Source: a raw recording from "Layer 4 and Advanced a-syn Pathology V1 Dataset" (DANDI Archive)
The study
Alpha-synuclein preformed fibrils, which seed Lewy-like aggregates, were injected into mouse primary visual cortex (V1), and neuronal calcium was imaged there in vivo. One part follows layer 4 at 3-6 months; the other follows Thy1-jRGECO1a mice at an advanced stage, 11-13 months.

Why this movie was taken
It is one of many recordings, not chosen for what it shows. Live Thy1-jRGECO1a mouse 1222, V1, 12 months after injection; the file does not say whether it received fibrils or was a control. The run is labelled DG, read as drifting gratings; stimulus times are not stored. Two-photon imaging of jRGECO1a, a red calcium indicator in excitatory neurons, brighter when they fire; it does not label aggregates. Left: fluorescence. Right: dF/F in the same field against each pixel's 30th percentile in this clip, black 0% to white +45%; fine speckle is noise, embossed edges are tissue motion. Raw frames 299-898 of 1500 at 10 Hz, 4 averaged per frame (0.4 s apart), 0-59.6 s of clip time. Frames were rigidly aligned and smoothed in time and space, so very brief events are blurred. Bleaching is not corrected; scale not recorded; the picture may be rotated or mirrored.

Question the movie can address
Which cells or regions change in brightness during the run, when, and are any changes shared across the field?

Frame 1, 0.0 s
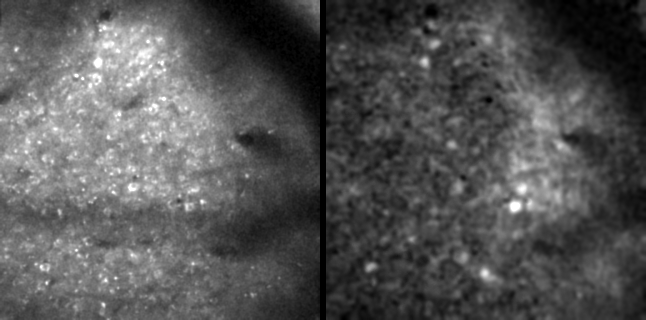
Excitatory neurons fill this patch of mouse V1, packed among a felt of dendrites and axons (the neuropil) and crossed by blood vessels, which probably account for the dark bands and pits because blood carries no indicator and absorbs light. When a neuron spikes, voltage-gated channels admit calcium, jRGECO1a binds it and brightens, then fades as pumps clear the ion. In anaesthetised Thy1-jRGECO1a mice the signal halves in 0.11-0.18 s after a grating response [PMC6181368], so brightness lasting a second or more here, beyond the movie's smoothing, implies continued spiking. In healthy V1, drifting gratings drive mainly the cells tuned to the orientation and direction shown, so activity should be sparse and change with the stimulus. The study asks how such activity fares with advanced alpha-synuclein pathology, but this mouse's treatment is unknown and aggregates are not labelled.

At the start a small minority of cells is active: a few soma-sized spots stand well above their own baseline, the strongest a neighbouring pair beside a vessel shadow, while most cells that look bright in raw fluorescence do not. Resting brightness therefore reflects indicator level and focus more than firing, and some steady puncta are probably indicator stored in lysosomes, as reported in these lines [PMC6181368]. The neuropil around that pair, extending along the shaded margin, is also diffusely raised. This could be summed activity in many fine processes, but slow drift in focus, blood volume or bleaching could produce it too; whether it fluctuates quickly will help decide.

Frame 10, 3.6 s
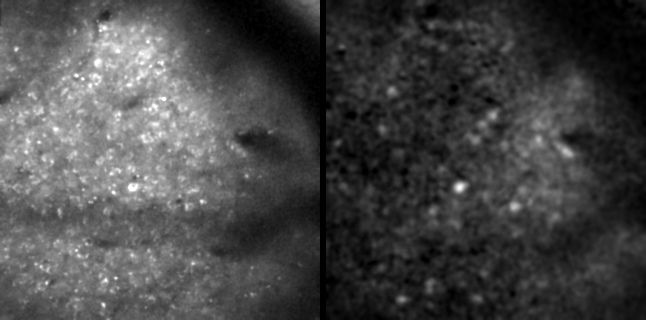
Different excitatory neurons take turns firing in short bouts, and the active set turns over almost completely within seconds. The vessel-side pair fades by about 1.2 s, and two cells near the top of the bright patch, at their peak at 0.4 s, have faded by then too. A ring-shaped neuron in the lower middle of the patch is bright by 0.4 s, has lost most of its signal by 1.6 s and flares again at 3.2-3.6 s. For an indicator this fast, each flare probably reports about a second of spiking rather than slow clearance from one burst. Three cells in a row become modestly active by 3.6 s, the lowest one leading at 3.2 s. Changing tuned drive could produce this, but so could spontaneous firing, since stimulus times are missing.

The diffuse signal peaks at 0.4-0.8 s, swells weakly again at 2.4-2.8 s, then sinks across most of the field by 3.6 s, lingering along the shaded margin. Such quick swings point toward shared neuropil activity on top of a slower trend. The elongated spot that brightens at the vessel edge from 1.2 s and peaks at 2.4 s, almost 60% above its surroundings, is more likely an active neuron or process than vessel movement, because the vessel barely shifts while it brightens.

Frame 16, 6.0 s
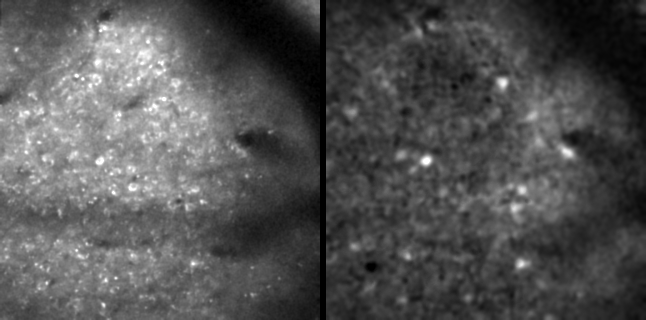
The excitatory cells keep passing activity from one small set to the next, and bouts differ in length. The lower-middle neuron's flare strengthens after 3.6 s, holds until about 4.8 s and is gone by 5.6 s. A plateau that long implies repeated spiking rather than one burst. One of the vessel-side pair, the cell nearer the shaded margin, starts again at 4.4 s, peaks at 4.8-5.2 s and fades, so their bouts overlap but are staggered. Of the three-cell row, only the upper cell continues, peaking around 4.0 s. By 6.0 s new cells have switched on, including an abrupt, strong one left of centre. Successive tuned responses or spontaneous activity remain possible.

One lower-left cell, active at 4.4-4.8 s, falls below its reference level at 6.0 s. The tissue around it holds position, so this is more likely the cell's own silent level than a shift or active inhibition: the reference is drawn from the whole clip, and a cell that fires often looks dark when it stops. The vessel-edge spot fades and reappears at 6.0 s in the same place, as a second bout in a neuron or process would. The margin's haze persists throughout, favouring a slow optical or blood-volume contribution beneath the brief neuropil swings.

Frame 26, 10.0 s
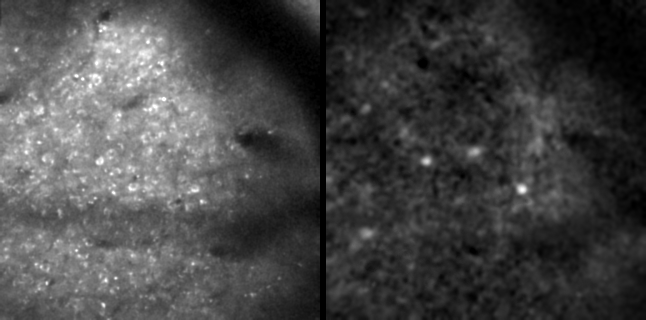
Activity broadens, then contracts: more excitatory neurons join in around 7.2-8.0 s than at 6.0 s, but only a few remain by 10.0 s. The ring-shaped lower-middle neuron, already active around 0.8 and 4.4 s, fires a third bout that builds from 6.8 s, peaks near 7.6-8.0 s and is nearly silent soon after 8.8 s. A central cell rises abruptly by 7.2 s, stays active through 9.6 s and then fades, implying repeated spiking. The vessel-side pair from the opening fires again in sequence: one cell peaks at 7.2 s, then its neighbour takes over at 8.0 s and outlasts it. The cell left of centre falls quiet and fires again at 10.0 s. Changing stimuli or spontaneous bouts could produce this.

An upper soma that was bright in raw fluorescence disappears after 8.0 s and falls below reference, and the earlier lower-left dip recurs at 9.2 s. Both cells have fired repeatedly and neither region moves, so pauses in usually active cells are the better reading. The wider neuropil swells twice, at 7.6 and 9.2 s, before it dims by 10.0 s and the margin haze thins. Two swells within two seconds fit shared bouts of activity better than slow optical drift.

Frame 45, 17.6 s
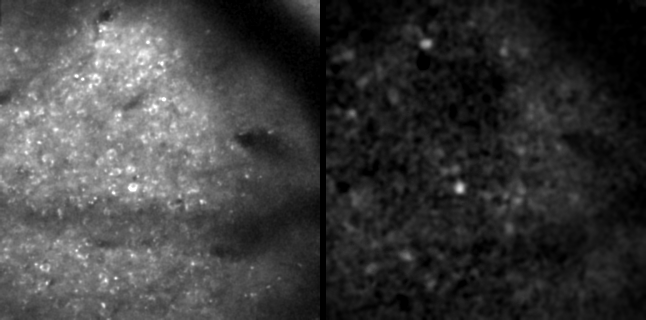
Activity swells, drains, and then the neuropil surges again: few cells are active at 10.0-11.2 s, many excitatory neurons across the field are active at 12.4-13.6 s, and by 16.0 s few remain. At 16.4-16.8 s the diffuse signal jumps by about 6% across the field within 0.8 s, then falls away by 17.6 s. Shared visual drive or a brain-state change such as arousal could recruit cells together, but without stimulus times I cannot choose. The central cell active at 10.0 s pauses at 11.2 s, fires strongly through 12.4-13.6 s beside a second active cell, and is faint at 15.2 s.

The upper soma that had dipped fires strongly from 11.6 to 13.2 s, falls back by 14.0 s, fires a weaker second bout at 14.8-15.2 s and is below reference again at 17.6 s. A far-left cell flares with it at 11.6-12.0 s. The neighbouring cells keep their shape and place, so these are pauses in a usually active cell. A cell just above it flares at 16.4 s during the diffuse surge, then fades; the forked streaks beside it could be dendrites or vessel movement.

The margin haze brightens at 11.2 s, thins by 12.4 s and partly returns at 14.8-15.2 s, so a slow, optical-only reading is too simple; neuropil activity or local tissue motion may contribute.

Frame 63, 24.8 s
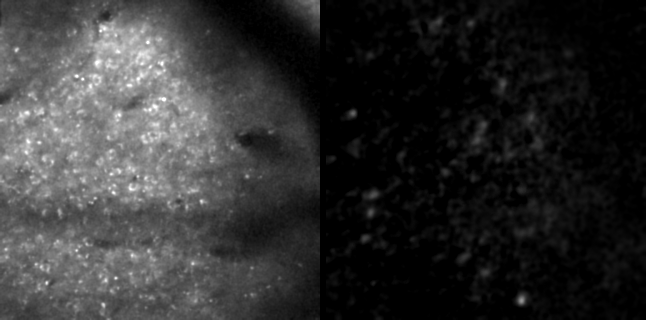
The excitatory population hands activity between small groups through two brief swells, then its diffuse signal collapses to the lowest level so far. The two cells leading at 17.6 s are near baseline by 18.8 s, when cells below the dark vascular band are active instead. During a small diffuse swell at 19.2-20.0 s one central and one upper neuron become strongly active together, and both have faded by 21.2 s, consistent with short spike bursts. The ring-shaped soma low in the patch is active at 17.6 s, silent at 18.8-20.0 s, and active again at 21.2-22.4 s. Such repeated bouts could reflect a recurring preferred grating or spontaneous bursting.

The diffuse signal climbs again across mid-patch from 21.2 s, peaks at 21.6-22.0 s with the ring-shaped soma, concentrates along the shaded margin at 23.6 s, then collapses nearly everywhere by 24.8 s, though a different cell low in the field remains active. A drop this fast argues against bleaching. Fixed bright puncta keep their contrast through the mid-patch swell, so neuropil activity explains it better than a focus shift; the vessel-edge streaks at 23.6 s suggest that local tissue movement adds to the late margin haze.

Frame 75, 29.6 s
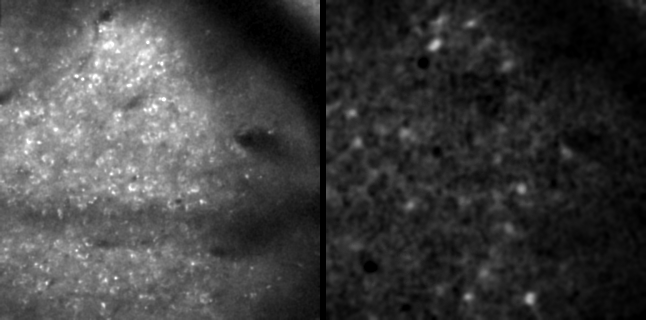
The excitatory population runs through a short bout of strong firing, falls nearly silent, and then the whole neuropil brightens abruptly. One cell below the dark vascular band flares at 26.4 s, stays bright at 27.2 s and is gone by 28.0 s. The ring-shaped soma low in the patch and the upper soma peak at 27.2 s, when several other cells are also active. At 28.0-28.8 s only scattered cells remain.

By 29.6 s the diffuse signal has risen by about 10% on both sides of the vascular band, while the deep vessel shadow gains little. Synchronous firing of dendrites and axons, perhaps visually driven or arousal-linked, fits this best: a focus shift or a change in illumination should also alter the contrast of fixed bright puncta, and that hardly changes.

Against this glow, the upper soma has fallen below reference within about 2.4 s of its peak, and a lower-left cell is also dark. Both keep their places among unchanged neighbours, so they are probably frequently active cells that have paused. Because the display clips at zero, such dips show only against a raised background.

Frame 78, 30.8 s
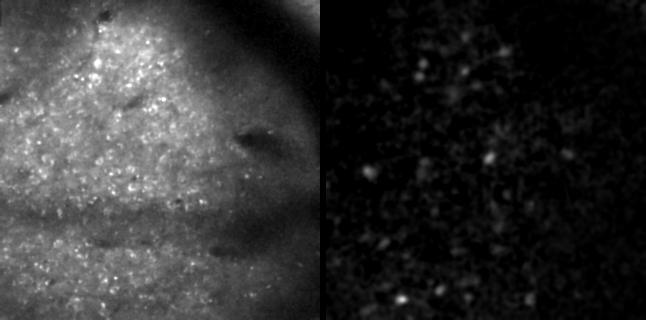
The shared glow ends quickly while individual excitatory neurons keep taking turns. It persists at 30.0 s, thins by 30.4 s and is nearly gone by 30.8 s. That is fast enough to be calcium clearing after a brief neuropil volley; fixed bright puncta hold their contrast through the episode, so a focus shift reversing is a weaker explanation.

The active cells turn over as it drains. The strong cell near the top is gone by 30.8 s, and one low in the field has faded to a trace. A cell left of centre appears at 30.0 s and strengthens by 30.4 s; a central cell and another low cell join by 30.4 s. The compact spot beside the vessel shadow peaks at 30.0-30.4 s in its usual place, more likely as a neuron or process than through vessel movement.

The upper soma, still below reference at 30.0 s, is above it by 30.8 s, opposite to the falling background, while its lower neighbour was active from 30.0 s. This favours resumed firing after a pause.

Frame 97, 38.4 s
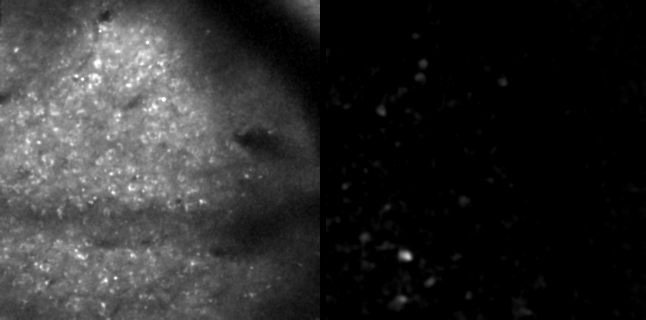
The excitatory network surges, rests, then recruits many cells in overlapping waves and shuts down again. After a lull at 31.6-32.0 s the neuropil brightens by nearly 10% across the field at 32.4-32.8 s, with one strong cell low in the field and a few at the patch's lower edge, and is gone by 33.6 s. Fixed bright puncta gain no contrast with it, so shared activity is likelier than a focus shift. The left-of-centre cell seen at 30.8 s stays silent through this surge and fires at 34.4 s.

From 35.2 to 37.6 s the neuropil, except toward the shaded margin, stays moderately raised while the cells under it change. By 36.0 s strong activity is scattered among distant cells, including one at the far left and the upper soma; by 37.2 s a mostly different set leads, and by 38.4 s nearly all of it has drained except one strong cell below the vascular band. Shared swells have so far come at irregular intervals of roughly 2-5 s. Repeated gratings or arousal could drive them, but stimulus times are missing.

The upper soma falls silent by 37.2 s while the glow continues, and reappears modestly with its lower neighbour once it clears. It keeps its place and shape, so this is another pause in its firing.

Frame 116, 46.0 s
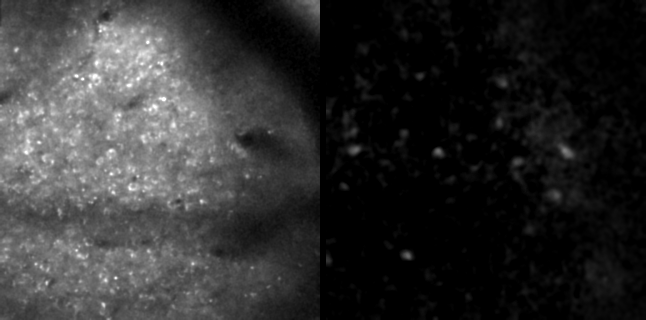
The excitatory network falls almost silent at 39.6 s, is recruited across the field by 40.8 s, then breaks back into small groups. Here many somata fire together while the neuropil rises only slightly, so somatic recruitment and diffuse glow need not scale together. The upper soma gives one of its strongest responses at 40.4-41.2 s, is gone by 42.4 s, and fires again more weakly at 43.6-44.0 s. Its neighbours stay visible in raw fluorescence while it comes and goes, which favours bouts of spiking over local movement. The same far-left cell is active with it at both times, as it was near 12, 24 and 36 s, so the two repeatedly fire together across a large part of the field, perhaps through shared tuning or common input.

Cells aligned toward the shaded margin build from 42.4 s, peak at 42.8-43.2 s and are fading by 43.6 s; a central neuron takes over at 44.8 s and is fading by 46.0 s.

At 46.0 s the haze returns mainly along the margin, together with the vessel-side spot and a changed vessel shadow, so local tissue movement may contribute there.

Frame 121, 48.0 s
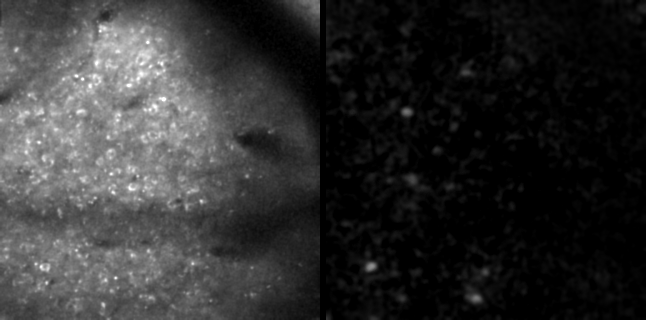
The excitatory network fires in a scattered volley, falls nearly silent, and then hands activity to a different small group. As the central neuron fades by 46.4 s, a cell below the vascular band and one near the patch's shaded side flare, stay bright at 46.8 s and decline by 47.2 s. Flares this brief fit short spike bursts followed by rapid calcium clearance. Because these somata brighten while the margin haze is thinning, their signal is probably their own spiking rather than borrowed neuropil glow. The vessel-side spot fades along with the haze, so a process at the vessel edge or local movement could link them.

By 47.2-47.6 s the neuropil drops below reference nearly everywhere, through shared quieting and probably a slight loss of focus, since fixed bright puncta also weaken a little. Yet a cell left of centre rises against this drop and persists to 48.0 s, and two neighbours low in the field trade the lead. That argues against uniform optical dimming as the whole story. A weak, patchy diffuse signal returns at 48.0 s.

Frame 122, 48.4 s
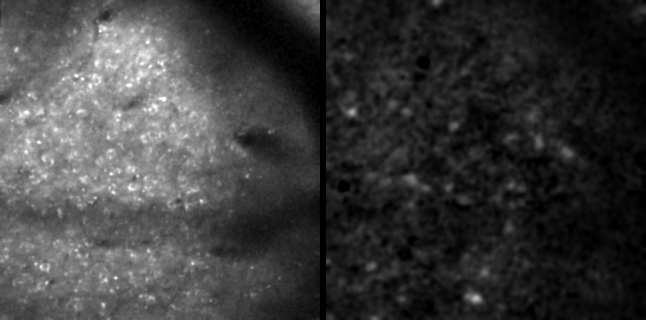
The neuropil brightens across much of the field within 0.4 s while the active excitatory neurons change over again. A synchronous volley in dendrites and axons could raise the signal this fast. Fixed bright puncta recover some contrast over the same moments, so a small return of focus probably adds to it, though too little to account for all of the rise. The spot at the vessel edge brightens again too.

The somata do not simply follow the glow. The left-of-centre cell fades slightly while its surroundings brighten, so it stands out much less, and one lower-left neuron also fades; meanwhile a far-left cell switches on and the leading cell low in the field strengthens. These opposing changes fit separate spiking and calcium clearance.

The upper soma and two others stand out as dark, soma-sized gaps. They are below their own reference, probably because frequent firing raised it and they are now silent, though they may have dipped earlier, hidden by clipping. The far-left cell that switches on is not the upper soma's earlier partner, which is silent too, so that pairing still holds.

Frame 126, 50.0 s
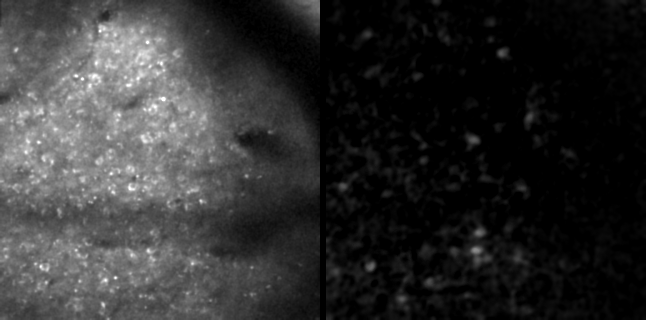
The excitatory network completes another brief shared episode, in which some somata peak with the neuropil and the strongest one slightly after it. The glow peaks around 48.8 s, together with the far-left cell and cells low in the field. A central neuron, about half risen then, peaks at 49.2 s, stays strong at 49.6 s as its surroundings dim, and is weak by 50.0 s. This opposition favours its own spikes over borrowed neuropil signal. Neuropil can peak early because it also reports axons and dendrites of cells outside the focal plane, but the offset is a single time step, and a soma that keeps spiking would outlast a brief volley in any case.

Several other somata flare around 48.8-49.2 s and decay. Two cells below the vascular band become prominent by 49.6 s and persist as the field empties, so the decline is not uniform optical dimming. The vessel-side spot rises and fades with the glow in its usual place; a process active with the rest of the neuropil, or local movement, could explain that.

The upper soma's dark gap disappears only because its background falls to the display floor; it shows no renewed firing.

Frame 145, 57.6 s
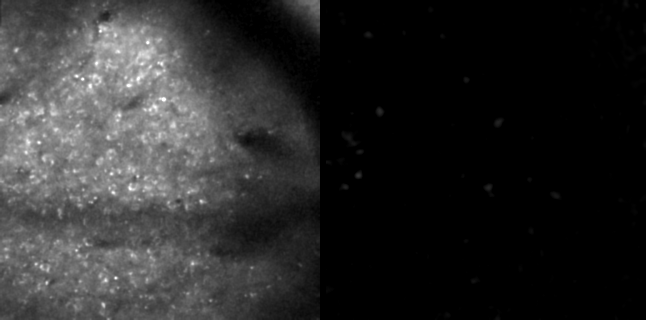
The excitatory network shifts its firing among small groups, then alternates between quiet spells and two brief recruitments. One lower-left cell fades by 50.4 s, starts again at 51.2 s, builds steadily to a peak at 52.8 s and is silent by 54.4 s. Its soma also brightens in raw fluorescence while the neuropil is mostly dim, so repeated spiking with calcium build-up is likely. Farther up, a pair at the left is active at 51.2 s and fades by 52.4 s.

From 52.8 to 54.4 s a weak glow spreads mainly through the left and upper neuropil without the vessel-side spot. Its strongest part, at 54.0-54.4 s, comes with a brief jolt of the whole field by a small fraction of a cell's width, and fixed puncta soften, so tissue movement probably contributes. At 55.2 s a far-left cell keeps firing while nearly everything else is silent. A broader glow follows at 56.4 s, mostly above the vascular band, with two strongly active far-left somata; here fixed puncta hold their contrast, so shared activity is more likely, and the vessel-side spot joins in.

By 57.6 s only faint, scattered somata remain, one of the quietest moments so far. Recovery between quiet spells argues against bleaching.

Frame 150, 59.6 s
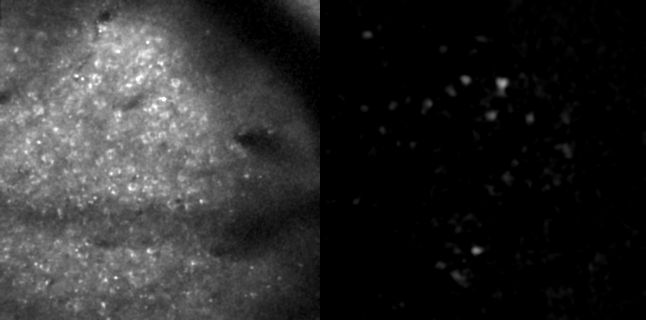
The excitatory network leaves its near-silence through another brief, staggered recruitment. One upper cell brightens at 58.0 s, then a strong cell low in the field fires at 58.4-58.8 s and is gone by 59.2 s, as a different cell below the vascular band takes over. The neuropil glow builds from 58.4 s, chiefly in upper tissue and along the shaded margin, and is draining by 59.6 s, while more somata stand out at 59.2 s and several remain at the end.

The strongest soma, near the margin, begins to brighten at 58.4 s together with the glow and is still rising at 59.6 s as its surroundings dim, and its ring brightens in raw fluorescence. Its start therefore gives no clear neuropil lead; it simply outlasts the glow, which favours its own spikes over borrowed signal. The vessel-side spot hardly returns, so the glow does not depend on whatever drives that spot.

Across the run, sparse cell-specific bouts alternate with partly shared recruitments; neither their trigger nor any effect of pathology can be identified here.

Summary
Excitatory neurons in mouse V1 spike, calcium enters, and jRGECO1a brightens and then fades as the calcium is cleared, halving in 0.11-0.18 s in anaesthetised Thy1-jRGECO1a mice [PMC6181368]. Here small, changing groups of cells fired in bouts of about one to several seconds, so bouts longer than a second imply repeated spiking. Most somata that were bright in raw fluorescence stayed near baseline. A vessel-side pair led at 0.0 s, faded by about 1.2 s and fired again in sequence at 7.2-8.0 s. One ring-shaped soma low in the patch fired repeatedly (about 0.8, 4.4, 8.0, 17.6, 21.6, 27.2 and 35.6 s).

Broader swells punctuated this turnover about every 3 s (range 1.6-5.2 s), the clearest at 7.6, 9.2, 12.8, 16.4, 21.6, 29.6, 32.4, 35.2-37.2, 40.8, 48.8 and 56.4 s, with near-silence at 31.6, 39.6, 55.2 and 57.6 s. Neuropil, the mesh of dendrites and axons, rose by 6-13% in the larger ones. Fixed bright puncta did not gain or lose contrast with these swings, so most are probably neural; focus or movement added to some (47.2-48.8 and 54.0-54.4 s). A slower fall, about 14% in the patch and twice that along the shaded margin, ran beneath them. Puncta dimmed only about 3%, so uniform bleaching does not explain it.

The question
The movie answers this largely. Individual cells change, and when: different somata lead at 0.0, 17.6, 30.8, 48.4 and 59.6 s, and some rise or persist while their surroundings dim (a left-of-centre cell at 47.2-47.6 s, a central cell at 49.2-49.6 s). Changes are also shared: diffuse signal rises across much of the field at 16.4, 21.6, 29.6, 32.4 and 48.8 s and drains within one to two seconds. The spot beside the vessel brightens in only some of these, keeps its place and is more likely a neuron or process than vessel movement. The movie cannot say whether gratings, arousal or spontaneous activity drove the changes, or whether pathology affects them.

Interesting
1. The upper soma alternates between strong activity (12.0, 27.2, 36.0, 40.8 s) and dips below its own reference (9.6, 17.6, 29.6, 42.8, 48.4 s). The dips are similar in size, about 10% below the surroundings, and its neighbours hold their place, so they are probably its silent level, dark only because it fires for nearly half the clip. A far-left cell fires with it again and again (near 4.8, 12, 24, 36, 40.4, 43.6 and 51.2 s), the best match among over 100 active cells. I am fairly confident of both patterns. Shared tuning or common input could explain the pairing; stimulus times and tuning curves would test it.

2. Neuropil and somata are recruited together: new somatic bouts start within one time step of the neuropil rise, and somata outlast the glow by about 0.4 s. The apparent neuropil lead at 48.8-49.2 s probably reflects continued somatic spiking, although out-of-plane axons and dendrites could contribute. The two need not scale, since many somata fired at 40.8 s with little glow. My confidence in the order is low, given smoothing. Faster imaging with axon-targeted and soma-targeted indicators could establish it.

3. Shared swells recur irregularly, without a clear rhythm. They could be grating responses or arousal-linked changes in network state. In other V1 recordings neuropil followed gratings more reliably than neighbouring somata and fluctuated coherently over at least 200 µm [PMC5519560]. I am fairly confident that the swells recur, but not of the cause. Aligning them to stimulus, pupil and running records, then comparing fibril-injected with control mice, would test both cause and any link to pathology.

